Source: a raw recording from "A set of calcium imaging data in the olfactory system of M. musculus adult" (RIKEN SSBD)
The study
In vivo two-photon GCaMP imaging of the adult mouse olfactory system (sensory neuron cell bodies, their axon terminals in glomeruli, and mitral/tufted cells). The collection compares activity during nasal airflow (natural breathing, artificial sniffing or continuous flow) and during odors at several dilutions.

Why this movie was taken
It is one odor trial, apparently of a series, in the olfactory bulb of a living, tracheotomized mouse. GCaMP3 (brighter when calcium rises) reports mitral/tufted cells, inferred to be dendrites in glomeruli. Odor: hexylaldehyde, 1:100 inferred from the file name. Artificial sniffing, one cycle per 0.6 s (inferred). Stimulus times are not recorded; onset near 55 s is inferred from other sampled trials, and the end is unknown. Both panels show the same 509 x 509 µm field (1.99 µm per pixel). Left: fluorescence in gray. Right: dF/F against the 48-53 s mean, blurred 4 µm: black no change, red +30%, yellow +80%, white +150% or more, blue -25%, cyan -50%. 88 frames, 0.429 s apart, 3-frame running mean, 39.9 to 77.3 s of an 81 s recording. No motion or bleaching correction; sniffs are not resolved, and flicker or banding may be aliasing.

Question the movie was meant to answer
Does calcium signal change in this field around the odor period, and if so where, when and in which direction?

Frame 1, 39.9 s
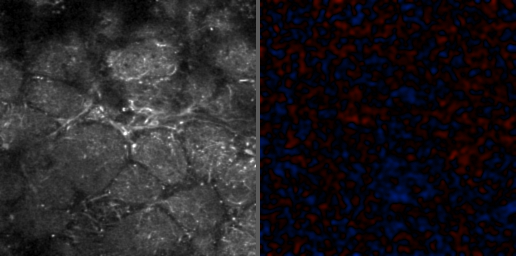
The mitral and tufted cells of this mouse olfactory bulb send apical dendrites up into glomeruli, where each tuft receives glutamate from sensory axons that, as known from other work, nearly all express one odorant receptor. GCaMP3 in the tufts makes the glomeruli visible as rounded, textured territories roughly 80-150 µm across. The dark seams between them probably hold unlabelled periglomerular cells, glia and vessels, and the bright fibres converging at the junctions are probably labelled dendrites or other processes of the same cells.

Calcium enters these dendrites when they depolarize and spike, while local inhibitory neurons can hold it down. Airflow alone can drive some sensory neurons mechanically, so artificial sniffing probably keeps part of this circuit active before any odor. Hexylaldehyde should then excite glomeruli whose receptors bind aliphatic aldehydes, and inhibition may quiet others.

About 15 s before the inferred onset, the tufts sit close to their reference level: calcium differences are weak and mostly a fine mixture of both signs. One glomerulus is slightly above reference and a neighbouring territory slightly below. These may be slow fluctuations in ongoing activity, but aliasing of sniff-locked signals or small tissue movement could produce them too. No glomerulus shows a clear response yet.

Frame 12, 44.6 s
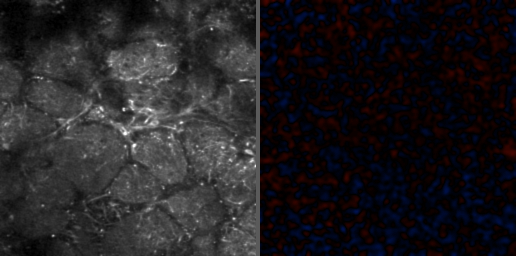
The mitral and tufted dendrites remain in their pre-odor state, with no glomerulus building a sustained calcium response and the field closer to reference at the end of this interval than at the start. This is still about 10 s before the inferred onset, so it shows how much the circuit varies before any odor effect is expected.

That variation is weak but partly glomerulus-shaped. The small glomerulus just below the central fibre junction dips, recovers, dips again around 43-44 s and returns toward reference. The textured glomerulus up and to its right is intermittently slightly above reference, then settles. Because the dip recurs in the same territory, random pixel noise alone is unlikely. Tufts in one glomerulus share sensory input and local inhibition, so their calcium could drift together, perhaps with airflow-driven drive. Aliased sniff-locked activity or slight tissue movement would look similar, and these dips do not establish odor-independent inhibition.

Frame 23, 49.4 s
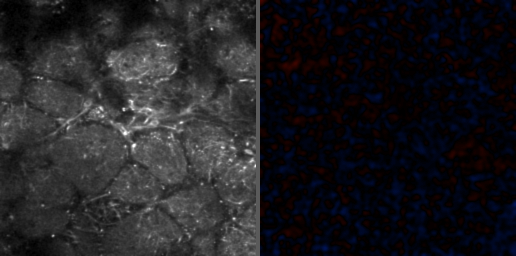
The mitral and tufted dendrites are still idling before the odor, about 5 s ahead of its inferred onset, and no glomerulus has started a sustained calcium rise. The glomerulus in the lower right corner begins slightly below reference, rises to about 5% above it near 47 s, and is slightly below again by 49.4 s. The seam beside it follows a little later by 3-4%, whereas the other lower glomeruli move by less than 2% and the right-edge one hardly at all. So local a swing fits a passing fluctuation in one tuft's input, with some out-of-focus light, better than a field-wide airflow effect, although aliased sniffing or slight tissue movement cannot be excluded.

One richly punctate glomerulus, to the right of the central oval one, behaves a little differently: it is faintly above reference, by 1-3%, from about 48.5 s while its neighbours drift down. Its tufts may share a small bout of ongoing input, but the change is barely larger than the flicker. The last second lies inside the reference window, so closeness to zero there is partly built in and does not prove that activity settled.

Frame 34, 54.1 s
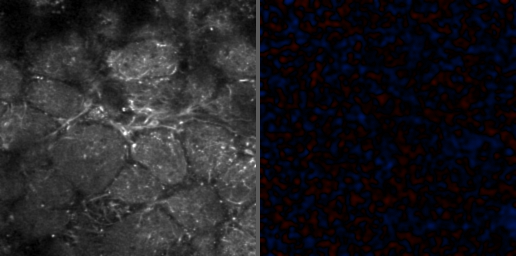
The mitral and tufted dendrites are still in their pre-odor state, and just before the inferred onset no glomerulus has started a sustained calcium rise or fall. The punctate glomerulus right of the central oval one, faintly above reference in the last note, loses that excess by about 51 s and sits slightly below reference at 54.1 s. This favors a passing fluctuation over the start of a response.

The small glomerulus beneath the oval one dips briefly near 50.2 s and recovers within a second, while a faint rise near 52.4 s spreads over several glomeruli and their seams. The first could reflect shared input or local inhibition within one glomerulus; the second again fits a common cause such as airflow-linked drive, aliased sniffing or slight tissue movement. Most of this interval helps define the reference, so its average flatness is built in. The brief swings show how large a change the odor must exceed.

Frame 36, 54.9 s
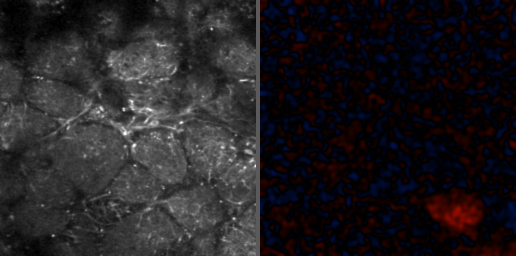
The mitral and tufted dendrites of one glomerulus have begun a calcium response, the first in this movie that clearly exceeds the earlier swings. The glomerulus lies below and to the right of the central oval one. Its tufts are at reference at 54.5 s, but by 54.9 s calcium is up roughly 10% across nearly the whole territory, reaching about 15% toward its lower middle. The rise stops at the seams, so tissue movement or a shared airflow effect fits poorly. It fits sensory axons of one receptor type, probably sensitive to hexylaldehyde, releasing glutamate onto tufts that share that input.

The timing matches the inferred onset near 55 s, though the running mean blurs the true start and dilutes the first rise. Adjacent glomeruli stay near reference. The slight deficit to its right was already present at 54.1 s, so it is not evidence of odor-driven inhibition. A faint rise of about 3% in the lower right corner may be a second response starting, but it is still within the flicker.

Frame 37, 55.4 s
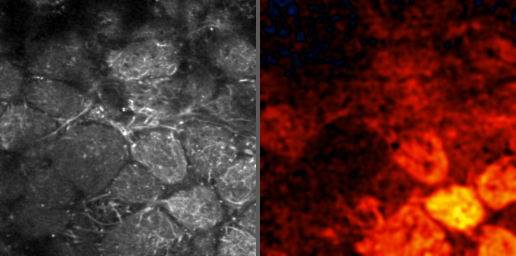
Hexylaldehyde drive now appears to recruit several glomeruli: the first responder climbs from about 10% to 70% above reference, while the mitral and tufted dendrites of at least four neighbours join it at roughly 30-45%. These are the oval glomerulus, the one at the right edge, the lower right corner (where a second response was suspected) and the large one below and left of the first. Separate boundaries and amplitudes fit parallel input from different receptor types. The first glomerulus's lead, about one frame, may reflect a more sensitive receptor, although averaging blurs onset times.

Calcium rises unevenly within the oval tuft, more along its rim and less in its core, perhaps because synapses or labelled branches are unevenly distributed. The large glomerulus left of it stays near reference, so its input is probably weak or offset by inhibition. A fainter rise elsewhere crosses seams; it could be weak activation, but out-of-focus fluorescence would also contribute.

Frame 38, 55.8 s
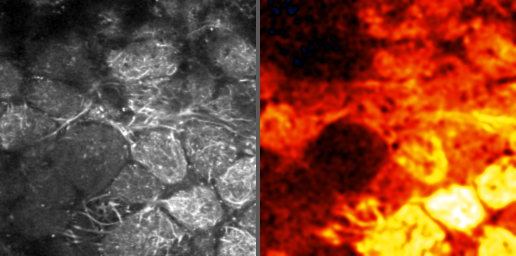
The odor response now spreads through much of the mitral and tufted network: the first responder reaches about 130% above reference, and its four recruited neighbours at least double their rise, to about 60-90%, with the oval one lowest. The running mean can stretch an abrupt calcium jump over three frames, so this steady climb need not mean slow recruitment.

Calcium also rises in the processes themselves. A fibre bundle running from the central junction to the right edge reaches about 70-80%, well above the adjacent tissue, and the curled fibres beside the large lower glomerulus brighten too. Out-of-focus glow alone would not pick out these fibres, so spikes are probably invading dendrites outside the tufts. The weaker rise across the upper right and left-edge glomeruli may still be partly glow.

The large glomerulus left of the oval one stays near reference, as does the upper left territory. This selectivity argues against a field-wide brightness artifact, but cannot separate weak input from inhibition.

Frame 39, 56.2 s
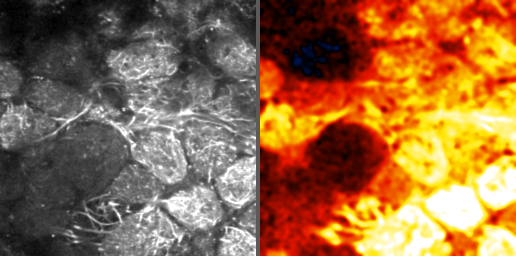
The mitral and tufted network is still climbing into its odor response, and the contrast between driven and undriven glomeruli is sharpening. The first responder now reaches about 150%, the top of the scale, and three of its neighbours approach that level at about 130%. The left-edge glomerulus with bright fibres roughly doubles its rise, to about 80%, and the fibre running from it toward the central junction reaches about 70%. Its outline and internal structure now support real activation there, more than the partial glow I allowed earlier; the same holds for the upper right glomeruli.

The large glomerulus left of the oval one stays within about 10% of reference despite active fibres along its rim, so its tuft is probably not receiving strong input. The dim upper left glomerulus does not join the rise: averaged over its territory it stays at reference, with only scattered specks a few percent below. Stray light from active neighbours would push it upward, so periglomerular or short-axon-cell inhibition could be hidden there, but so far its calcium shows no fall larger than the flicker.

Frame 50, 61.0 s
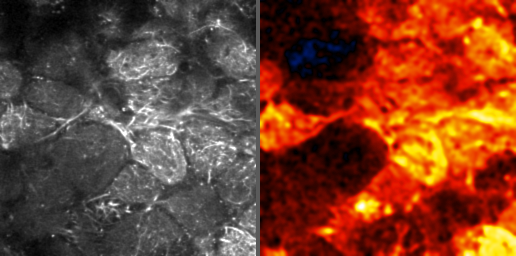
The mitral and tufted response splits into transient and sustained glomeruli. The first responder, about 150% at 56.2 s, is already falling by 57.1 s, reaches about 40% by 58.0 s and 10% by 61.0 s. The right-edge glomerulus collapses almost as fast, and the large lower one follows about a second later with most of its curled fibres, though the brightest part of that cluster stays near 100%. The oval and lower right corner glomeruli decline only partly, to about 65% and 90%, and the rightward fibre bundle also remains near 90%.

This steep fall approaches GCaMP3's own decay, so firing in those tufts probably dropped abruptly. If odor is still present, the earliest, strongest glomerulus failing first suggests depolarization block or adaptation of its sensory neurons, or strong local inhibition. If odor has ended, the others are firing or clearing calcium more slowly.

The upper left territory sinks to about 3% below reference, with patches near 7%. Part of that descent may be fading stray light, since the dark tissue beside it loses about as much of its glow; a territory lying below reference amid that glow still makes inhibition plausible, although bleaching could contribute.

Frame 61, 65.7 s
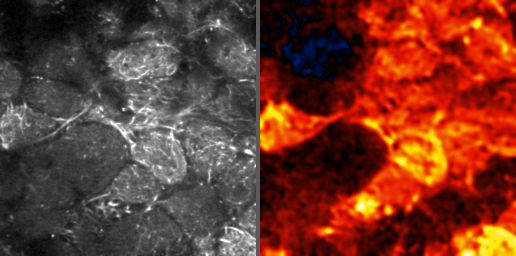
Some mitral and tufted cells now sustain their response while others drop out. The oval glomerulus sags only slightly, from about 70% to 60%, the lower right corner one holds near 75-85%, and the left-edge glomerulus even climbs slightly, to about 55%. GCaMP3 would lose a brief signal well within this time, so calcium must still be entering these tufts, through lingering odor or self-sustained firing.

The rightward fibre bundle falls from about 85% at 61.4 s to 50% at 64.0 s and 30% at 65.7 s. That is slower than the first responder's collapse, suggesting a gradual decline in firing. Because the oval tuft does not fall with it, much of the bundle probably belongs to other cells. The punctate glomerulus and the small territory above the left-edge one also fade, so adaptation or inhibition probably differs among glomeruli. A thick bright process at the right edge, beside the punctate glomerulus, moves the other way, doubling its rise from about 25% to 55%, so some cells gain drive while their neighbours lose it.

The upper left deficit broadens slightly but stays near 3%; inhibition remains plausible, with bleaching unexcluded. The brightest curled fibres still hold near 100%.

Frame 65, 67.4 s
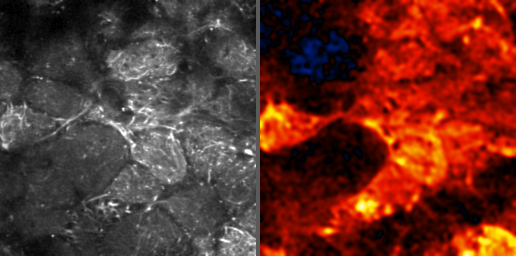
The mitral and tufted cells of the oval glomerulus may be starting to lose their sustained drive, and they are not alone. The oval tuft stays near 60% until about 66.6 s, then drops to roughly 45% by 67.4 s, in core and rim alike. The lower right corner tuft falls in the same step, from about 75% to 60%, and the small territory between it and the right-edge glomerulus almost halves. The large upper and left-edge glomeruli weaken too, and the rightward fibre bundle slips further, to about 20%. So coordinated a drop points to a shared cause, such as fading odor, more than to adaptation or inhibition acting separately in each glomerulus. The brightest curled fibres barely change, at a little over 90%, so their cells probably have another source of drive.

The steepest part is a single frame and needs confirmation. The undriven glomerulus left of the oval one and the territories near the collapsed first responder also gain specks slightly below reference, so a small shared component, such as aliased sniffing, tissue movement, less stray light or bleaching, probably contributes. The upper left deficit persists, nearer 5% now, but with the surrounding glow weakening the case for inhibition is unchanged.

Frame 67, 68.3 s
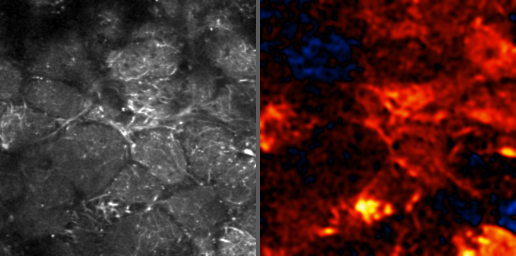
The mitral and tufted network is losing its odor drive in many glomeruli at once. The oval tuft confirms last note's drop, falling from about 45% to 15% above reference. The left-edge glomerulus more than halves its rise, to about 20%, while the small glomerulus beneath the oval one, the punctate one to its right and the large upper one fall to near reference. The lower right corner tuft follows more slowly, to about 40%. So synchronous a fall fits odor ending near 67 s better than separate adaptation. If so, the first responder failed near 57 s with odor still present, which favors adaptation, depolarization block or inhibition there.

Some structures escape. The brightest curled fibres still reach about 100% and the upper right glomerulus holds near 30%. The textured territory beside the central junction and the rightward fibre bundle even turn upward, each from about 20-25% to 30-35%, while their neighbours empty. That opposite movement argues against a field-wide brightness loss and suggests that some cells are released or newly driven as odor leaves. The small territory between the right-edge and corner glomeruli slips about 5-10% below reference; post-odor inhibition or lost ongoing drive is plausible, with bleaching unexcluded.

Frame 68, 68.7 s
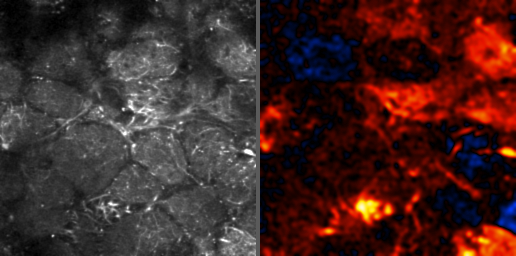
The mitral and tufted network keeps shedding its odor drive, and the tufts that lost it now separate into two end states. The oval tuft finishes its fall, from about 15% to near reference, as does most of the large upper glomerulus. The punctate glomerulus overshoots: the core of its tuft drops to about 5% below reference, and the small territory between the right-edge and corner glomeruli to about 11% below.

Bleaching alone should not dip one glomerulus while the adjacent oval one stops at reference, so post-odor inhibition or loss of ongoing drive becomes more plausible. Thin fibres crossing the punctate glomerulus remain about 20% above reference, so they probably belong to more active cells, although a small tissue shift could exaggerate that contrast.

The lower right corner tuft is still declining, to about 35%, whereas the textured territory by the central junction and the brightest curled fibres hold. The rightward fibre bundle edges up again, to about 36%, and the upper right glomerulus rises from about 28% to 35%. Because these cells gain calcium while neighbours empty within about a second, slow clearance cannot explain them; they are probably firing more as the odor leaves.

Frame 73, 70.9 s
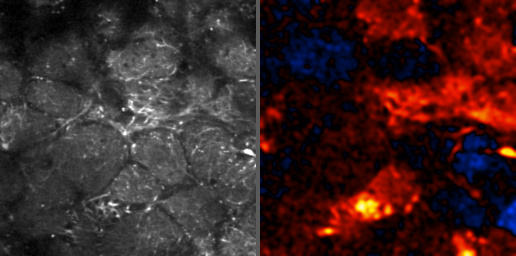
After most tufts lost their odor drive, part of the network becomes active again. The rightward fibre bundle climbs further, to about 45% near 70 s, and the territory between it and the textured one rises from about 17% to 25%. The small glomerulus beneath the oval one, near reference at about 69 s, fills gradually to roughly 15% by 70.9 s, up to its own boundaries. These gradual rises resemble the off-responses seen occasionally in mitral cells, though not detected in external tufted cells, in another mouse study [PMC4219419]. Release from inhibition, or sensory neurons recovering from block as odor thins, could produce them; slow odor washout is another possibility.

The lower right corner tuft drains steadily, from about 30% at 69.1 s to under 10% at 70.9 s, except near its lower edge, so its offset began with the others and simply ran longer. The upper right glomerulus peaks briefly near 37% and then sinks to about 18%. The large upper glomerulus settles at or barely below reference, while the punctate core reaches about 8% below, possibly through inhibition or lost ongoing drive. The brightest curled fibres stay near 90%.

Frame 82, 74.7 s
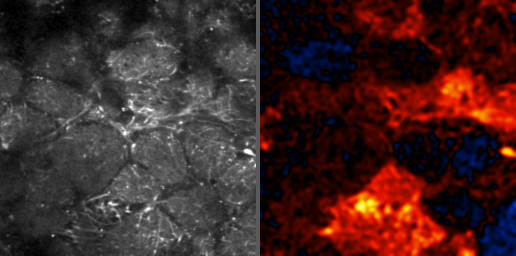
Post-odor activity reaches another part of the mitral and tufted network: the large lower glomerulus, which lost its response during the odor, switches back on. Its tuft stays near reference through 72.6 s, reaches about 15% by 73.4 s and roughly 30% by 74.7 s, filling its territory up to the seam with the first responder. A fresh rise some 6 s after the inferred odor end weakens simple slow washout as the explanation. Sensory neurons recovering from block as odor thins would fit, as would release from local inhibition. The first responder still sits barely below reference; if it is the most sensitive, block could simply last longer there.

The small glomerulus beneath the oval one strengthens slowly to about 23%, and the territory above the rightward bundle to about 35%, while the bundle itself holds near 45%. Meanwhile the upper right glomerulus fades to below 10% and the lower right corner tuft passes to about 7% below reference, so activity is redistributed, not rising everywhere. The punctate glomerulus partly recovers from its undershoot, which argues against bleaching as its main cause.

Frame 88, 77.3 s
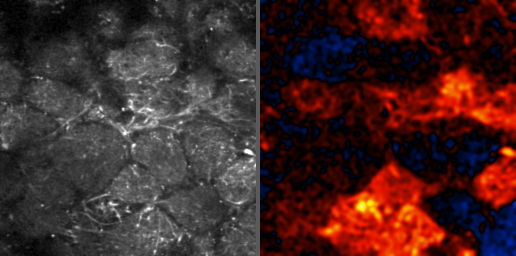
The mitral and tufted cells of the right-edge glomerulus, which fell silent during the inferred odor period, now switch back on. Their calcium leaves reference faintly at about 74.3 s, stands near 8% at 75.2 s, then climbs faster to about 22% by 76.4 s and 27% at the end. The rise fills the tuft up to its seams, while the punctate neighbour and the first responder stay slightly below reference, so movement or stray light fits poorly.

Collapse ran first responder, right-edge, large lower glomerulus; recovery so far runs the other way, with the large lower one first, then the right-edge one, and the first responder still off. Sensory neurons with the most sensitive receptors leaving block last, as odor thins, would give this order, but three glomeruli are few and release from inhibition remains possible.

The large lower glomerulus reaches about 35-40%, and the small one and the rightward bundle keep their activity. The glomerulus above the left-edge territory has crept up to about 10%, while the lower right corner tuft lies about 9% below reference. The circuit has not returned to its pre-odor state when the movie ends.

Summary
Mitral and tufted cells gather sensory input through dendritic tufts in glomeruli, where local inhibition shapes their firing. From 39.9 to 54.5 s, GCaMP3 reports only weak swings, up to about 5%. At 54.9 s one glomerulus, below and right of the oval one, rises about 10%. By 55.4 s at least four others have joined, and by 56.2 s the first reaches about 150% while fibres between glomeruli are active too.

The responses then diverge. The first responder, the right-edge and the large lower glomeruli collapse between about 57 and 61 s, whereas the oval, left-edge and lower right corner tufts keep about 55-85% until 67 s. Most of these lose calcium together at 67-68.7 s, probably because odor ends; the corner starts with them but takes until about 71.5 s. As they fall, the rightward fibre bundle turns up, from 22% to 47% by 70 s. Later the small glomerulus beneath the oval one (from 69 s), the large lower one (73 s) and the right-edge one (from about 74.5 s) become active. At 77.3 s the corner lies 9% and the first responder about 3% below reference.

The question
Calcium clearly changes in the field; attribution to odor is only partly answered. Rises dominate: they begin in one glomerulus at 54.9 s, spread widely by 56.2 s, and are sorted into brief and sustained responses by 61.0 s. Most sustained responses are lost by 68.7 s, and a different set is active at 77.3 s. The large glomerulus left of the oval one stays within about 10% of reference. Falls are smaller: the upper left territory is 3-5% below reference from 61.0 s onward, and several tufts undershoot by 5-13% after 68 s. Glomerular borders argue against a field-wide artifact. Two other hexylaldehyde trials of this field repeat the first responder, the collapse order, the shared fall at 67-68 s and the late rises, so the pattern is locked to the trial. None is a blank and stimulus times are inferred, so an airflow or timing effect cannot be formally excluded.

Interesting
1. Reversed order. Collapse ran first responder, right-edge, large lower; the large lower then reactivated before the right-edge, and the first responder never did, in all three trials. The most sensitive sensory neurons may enter depolarization block and leave it last. Confidence in the order is good; in block it is low, since olfactory marker protein normally protects sensory neurons from such silencing [PMC7198493], and inhibition can also hold back the most sensitive glomeruli at high concentration [PMC11908152]. Imaging sensory axon terminals across dilutions would test it: block predicts lost terminal signals and less collapse at weaker odor.

2. Lasting deficit. The upper left territory goes below reference after onset and stays there to the end, beyond the inferred offset. It does so in all three trials while other quiet tissue ends at or slightly above reference, so bleaching alone fits poorly. This may be lateral inhibition; confidence is moderate for the dip, which is only about 5%, and low for its cause. Blank trials would settle bleaching, and local GABA receptor block should abolish inhibition.

3. Fibres out of step. The brightest part of the curled cluster stays near 100% at 68.3 s, when the large lower tuft is near reference, and the rightward bundle rises as most tufts fall. They probably belong to cells with another input, self-sustained firing or off-responses, which occur occasionally in mitral cells [PMC4219419]; confidence is moderate. Sparse labelling and tracing would identify the parent tufts.

